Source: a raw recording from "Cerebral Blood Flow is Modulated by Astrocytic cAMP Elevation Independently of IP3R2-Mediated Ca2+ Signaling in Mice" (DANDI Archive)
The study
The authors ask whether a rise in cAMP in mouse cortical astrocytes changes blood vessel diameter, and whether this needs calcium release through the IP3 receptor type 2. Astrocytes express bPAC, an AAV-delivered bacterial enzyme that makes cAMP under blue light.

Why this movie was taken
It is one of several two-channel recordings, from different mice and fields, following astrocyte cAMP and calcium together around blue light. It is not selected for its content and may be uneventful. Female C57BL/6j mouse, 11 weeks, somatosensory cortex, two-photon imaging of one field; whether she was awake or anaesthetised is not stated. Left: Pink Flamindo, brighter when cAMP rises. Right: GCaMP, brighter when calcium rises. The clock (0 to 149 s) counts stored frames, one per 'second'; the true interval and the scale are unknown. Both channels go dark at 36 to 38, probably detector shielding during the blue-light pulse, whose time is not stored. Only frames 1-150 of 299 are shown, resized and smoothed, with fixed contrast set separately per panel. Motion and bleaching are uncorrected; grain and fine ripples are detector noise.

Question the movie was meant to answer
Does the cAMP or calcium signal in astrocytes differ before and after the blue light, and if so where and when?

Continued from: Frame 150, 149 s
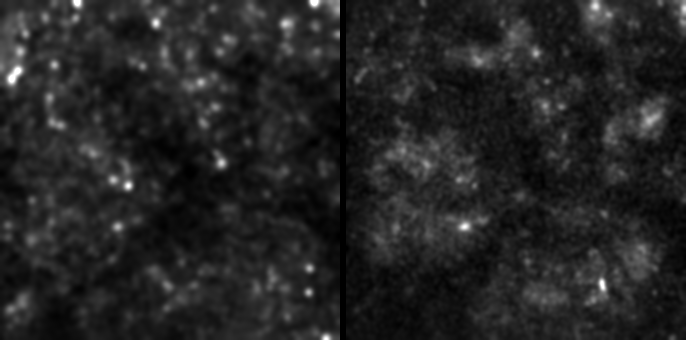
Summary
Cortical astrocytes normally make cAMP through Gs-coupled receptors, while most of their larger calcium events come from IP3R2 release. bPAC should make cAMP directly in blue light, bypassing those receptors. From 0 to 35 s the astrocytes rested, with weak Pink Flamindo and patchy GCaMP. After the dark frames, probably the light pulse, tissue lay in a shifted plane. Calcium then rose over nearly the whole field at 38 to 40 s, three-fold or more in the strongest territories, shifted between them at 40 s, and fell by 42 s with no spreading front. Stores probably released calcium briefly before pumps cleared it.

Weaker multi-territory rises, covering up to about a third of the field, followed tissue shifts at 74 to 79 and 128 to 130 s; the 86 s shift brought almost none. One upper paired cluster stayed active from 118 to about 140 s. Pink Flamindo was about a fifth brighter at 38 to 40 s, fell with calcium, stayed 7 to 9% above rest until about 70 s, then returned as the plane did.

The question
The movie answers this partly. Calcium clearly differs after the probable light, at 38 to 42 s, in the clump, upper, right-edge and paired lower territories and beyond, and it does not last. Pink Flamindo differs too, but most of that is not secure evidence for cAMP. At 38 s it matches the effect of a similar plane shift at 127 s. At 39 to 42 s it follows GCaMP place by place at about one-seventh of its change, the ratio also seen in later spontaneous events and in other mice, as bleed-through would. The 7 to 9% left until about 70 s is as large as noradrenaline-driven cAMP responses in other work (PMC6981284), but the plane was displaced throughout and the signal drifts by about 4% late on, so a modest cAMP rise is neither shown nor excluded.

The cause of the calcium event stays open. In three recordings from outside this mouse, calcium also peaked in the second frame after the dark frames, which ties the event to the pulse. In a second recording of this same field, however, it peaked in the same territories several frames later, just after a tissue shift. Light could act through bPAC or by arousing the mouse, and brief noradrenaline release raises astrocyte calcium with little cAMP (PMC6981284). The need for IP3R2 is untested here.

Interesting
1. Calcium filled a clump around a small dark gap (39 to 41 s), where Pink Flamindo spots also brightened. Processes may surround a vessel or unlabelled cell. The paired Pink Flamindo signal is probably bleed-through, because its ratio to GCaMP is constant. A vessel dye and a cAMP-insensitive Pink Flamindo would test both ideas.

2. The same processes fired more than once: one below the lower paired spot at 75 to 76 and 129 s, one beside the right-edge patch at 57 and 137 s, while the upper paired cluster stayed active from 118 to about 140 s. This suggests fixed, independent calcium compartments. I am moderately confident, as plane shifts blur parts of their course. Volume imaging, IP3R2 knockout and blocking calcium entry could identify the source.

3. A plane shift as large as that at 38 s occurred at 127 s, yet the calcium that followed was several-fold weaker. Light may add to arousal, or the stores and receptors may still have been recovering. Confidence is low with one strong event. Repeated pulses with bPAC-negative controls, movement tracking and adrenergic blockers would test it.

